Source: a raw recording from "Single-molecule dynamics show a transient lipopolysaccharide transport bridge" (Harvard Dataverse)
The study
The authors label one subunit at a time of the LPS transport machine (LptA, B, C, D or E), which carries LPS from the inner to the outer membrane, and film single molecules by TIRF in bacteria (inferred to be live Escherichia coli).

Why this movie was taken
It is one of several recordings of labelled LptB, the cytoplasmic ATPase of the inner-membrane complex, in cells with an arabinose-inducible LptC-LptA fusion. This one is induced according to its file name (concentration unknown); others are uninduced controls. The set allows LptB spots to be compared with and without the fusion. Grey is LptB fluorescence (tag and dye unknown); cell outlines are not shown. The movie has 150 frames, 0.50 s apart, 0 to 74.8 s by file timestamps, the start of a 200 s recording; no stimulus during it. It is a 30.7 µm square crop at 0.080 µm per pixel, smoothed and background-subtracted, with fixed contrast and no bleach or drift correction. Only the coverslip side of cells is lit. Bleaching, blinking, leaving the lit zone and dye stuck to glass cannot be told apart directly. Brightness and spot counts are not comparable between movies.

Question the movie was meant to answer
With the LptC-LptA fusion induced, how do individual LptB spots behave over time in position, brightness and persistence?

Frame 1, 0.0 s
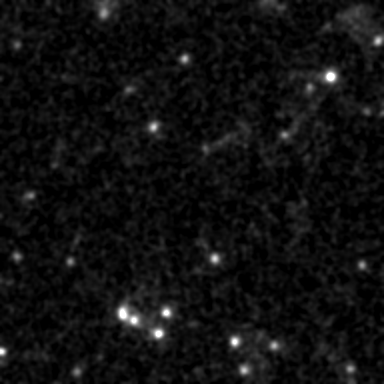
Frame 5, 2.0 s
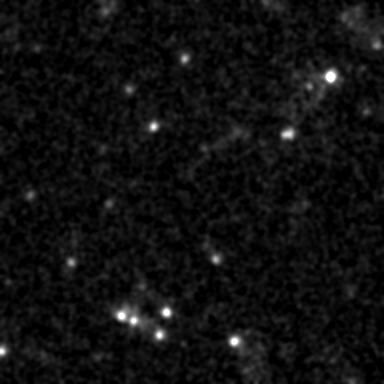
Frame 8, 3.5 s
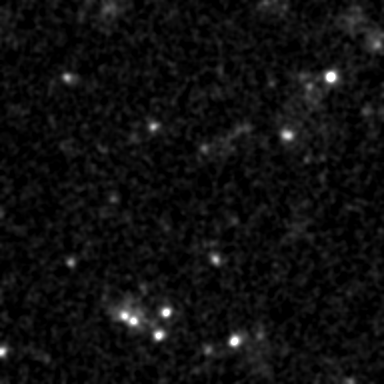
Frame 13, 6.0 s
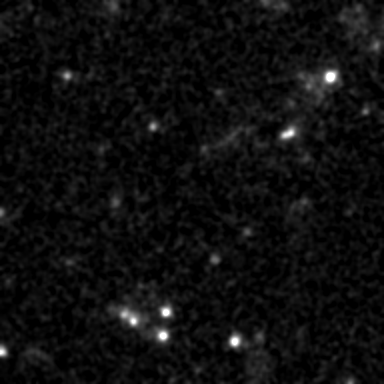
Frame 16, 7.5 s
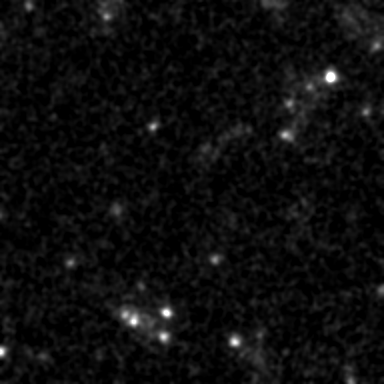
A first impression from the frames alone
Many LptB sites lost just after illumination starts light again 7-50 s later at the same place. Seen: about half a dozen dim LptB spots vanish in the first 2 s. Several of these places relight: lower right after about 7 s dark, below the lower pair at about 17 s and repeatedly after, the right-hand site at about 34 s, and the lower left at about 40 s, all within about 0.1-0.2 µm. The left-middle site stays dim to about 9 s and is lit again near 53 and 61 s. Established: dyes are often driven into long dark states when illumination begins. Inference: much of the initial loss is reversible shelving on complexes that never moved, so it would wrongly count as short tether lifetimes. The alternative, LptD-LptE anchors that catch a new LptB, would not favour places lit at laser onset.

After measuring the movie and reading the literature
Early-lost spots relight no more than later ones
Four of the fluorescent spots that went dark within about three seconds of the start lit up again 8-40 seconds later within about 50 nm of the same place, but across six movies spots lost early came back no more often (14 of 55) than spots lost later (133 of 443), so nothing here points to a special effect of switching on the laser; the cause, most plausibly ordinary dye blinking, was not tested.

The tests that would decide the cause, changing laser power, pausing in the dark, and imaging dye without LptB, cannot be run on these files. What can be tested is whether early-lost spots relight in place, and whether they do so more than others.

LptB is the inner-membrane ATPase of the LPS transport machine, seen here as single spots. Four of the five named sites go dark in the first seconds and light again at 8.5, 17, 34 and 40 s. The fifth fades over 10 s and never goes fully dark, and five other early-lost sites stay dark. Drift explains most of the apparent displacement; corrected, the four return within 9-47 nm. By the tracking criterion 4 of 7 sites lost by frame 4 relit, against 0/97 and 1/71 at shifted positions. In the four sparse movies, arrivals are about six times denser within 80 nm of a lost spot than just outside it.

The special role of laser onset is not supported. Over six movies 14/55 onset and 133/443 later-lost sites relit within 60 frames, odds ratio 0.80 (0.43-1.53), and 19/55 against 92/238 within 100. This meets the first reader's refutation rule, though the intervals leave room for a moderate effect and one dense movie supplies nearly half the cases. Evidence leaning the other way is confined to the main movie: relighting 4/7 against 9/21 (p=0.67) and early loss 10/27 against 17/84 (p=0.12). The five other movies show no excess early loss (45/226 against 151/793). In dense movies onset spots of all lit times relit less often (13/84 against 106/356, p=0.009), but not when lit time is matched.

The cause remains inference. Four of five named sites lie off visible cell haze, and off-cell sites relight at rates not distinguishable from on-cell ones (16/76 against 33/118, and 62/235 against 57/205), which makes LptD-LptE anchors a poor general explanation. Without outlines, faint cells could be missed. I expected brightness to match across the gap if one dye blinks. It does over 49 pairs (rho 0.43), but not for the 9 onset pairs (-0.17), and no better than for neighbours. Blinking is thus favoured on position and precedent, not proved; renewed sticking of dye to glass is open. Smoothing could also merge two emitters.

The nearest paper opened, PMC11301680, reports rapid initial deactivation and long off-states of TMR in live E. coli. PMC7536177 shows fixed emitters blinking in place. The source paper could not be read. New here is only the count: early-lost spots in these movies are not shown to be special.

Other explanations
(1) Laser-onset shelving as a special source of the relights (first reader): about 12%. For: the non-significant leanings in the main movie (4/7 against 9/21; early loss 10/27 against 17/84). Against: 14/55 against 133/443 over six movies, and no early-loss excess in the five others. The deciding tests (laser power, dark pause) cannot be run here.
(2) Dye or labelled debris landing again at a sticky glass site: about 18%. For: off-cell sites, continuing new arrivals, no brightness match beyond neighbours. Against: nothing decisive.
(3) LptD-LptE anchors catching a new labelled LptB: about 7% for the named sites; open for the one on-cell site, below the lower pair. Against: off-cell sites relight at a similar rate. For: brightness does not prove it is the same molecule.
(4) Chance or linking errors: about 3% for the main movie (0/97 and 1/71 in shifted controls). In the other three sparse movies shifted controls run 0-5%. In the dense movies nearby (0.64 um) controls run 2-19%, so some of those relights are neighbours; this weakens the pooled comparison.

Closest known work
Nearest, PMC11301680 (opened, passages): MutS-HaloTag-TMR in live E. coli; most dyes start on, deactivate rapidly, then switch with long off-states, and the authors wait 30-60 s after laser onset. Same: early loss and later re-emission of a dye in live E. coli. Differs: MutS, dense labelling, short exposures, dye known; no onset versus later site comparison in the passages read. It supports the premise that onset deactivation exists for some dyes, but not that it operates here.
PMC7536177 (opened, passages): immobilised PA-JF549, CAGE635, PS-CFP2 and mEOS3.2 blink over seconds with long off-time tails. Same: fixed emitters return in place. Differs: in vitro, photoactivatable or photoswitchable fluorophores.
PMC8727689 and PMC11898776: openings in search results only, not opened; Lpt stability and LPS transport, not dye persistence.
Left as new: only the count for these LptB movies.

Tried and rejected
Chance: rejected for the main movie with shifted controls. Real displacement of 60-120 nm: mostly shared drift. Onset enrichment of relighting: not found, though a moderate effect is not excluded. Excess early loss: suggestive in the main movie only (tested). On-cell specificity: not found. Brightness match as proof of one molecule: dropped, it failed the neighbour control and the onset pairs alone.
Processing: the static background and fixed contrast cannot switch one site on and off; smoothing and 2x enlargement can merge neighbours closer than about 250 nm, so two emitters could pass as one. The excerpt is a spot-rich crop of the first 75 of 200 s, which biases toward crowded areas and misses later returns; no projection was used to find events, but the median projection defined the cell mask and can miss faint cells.
Small numbers: 3-11 onset cases in five of six movies; the dense movie other5 supplies 24 of 55 onset and 216 of 443 later cases.

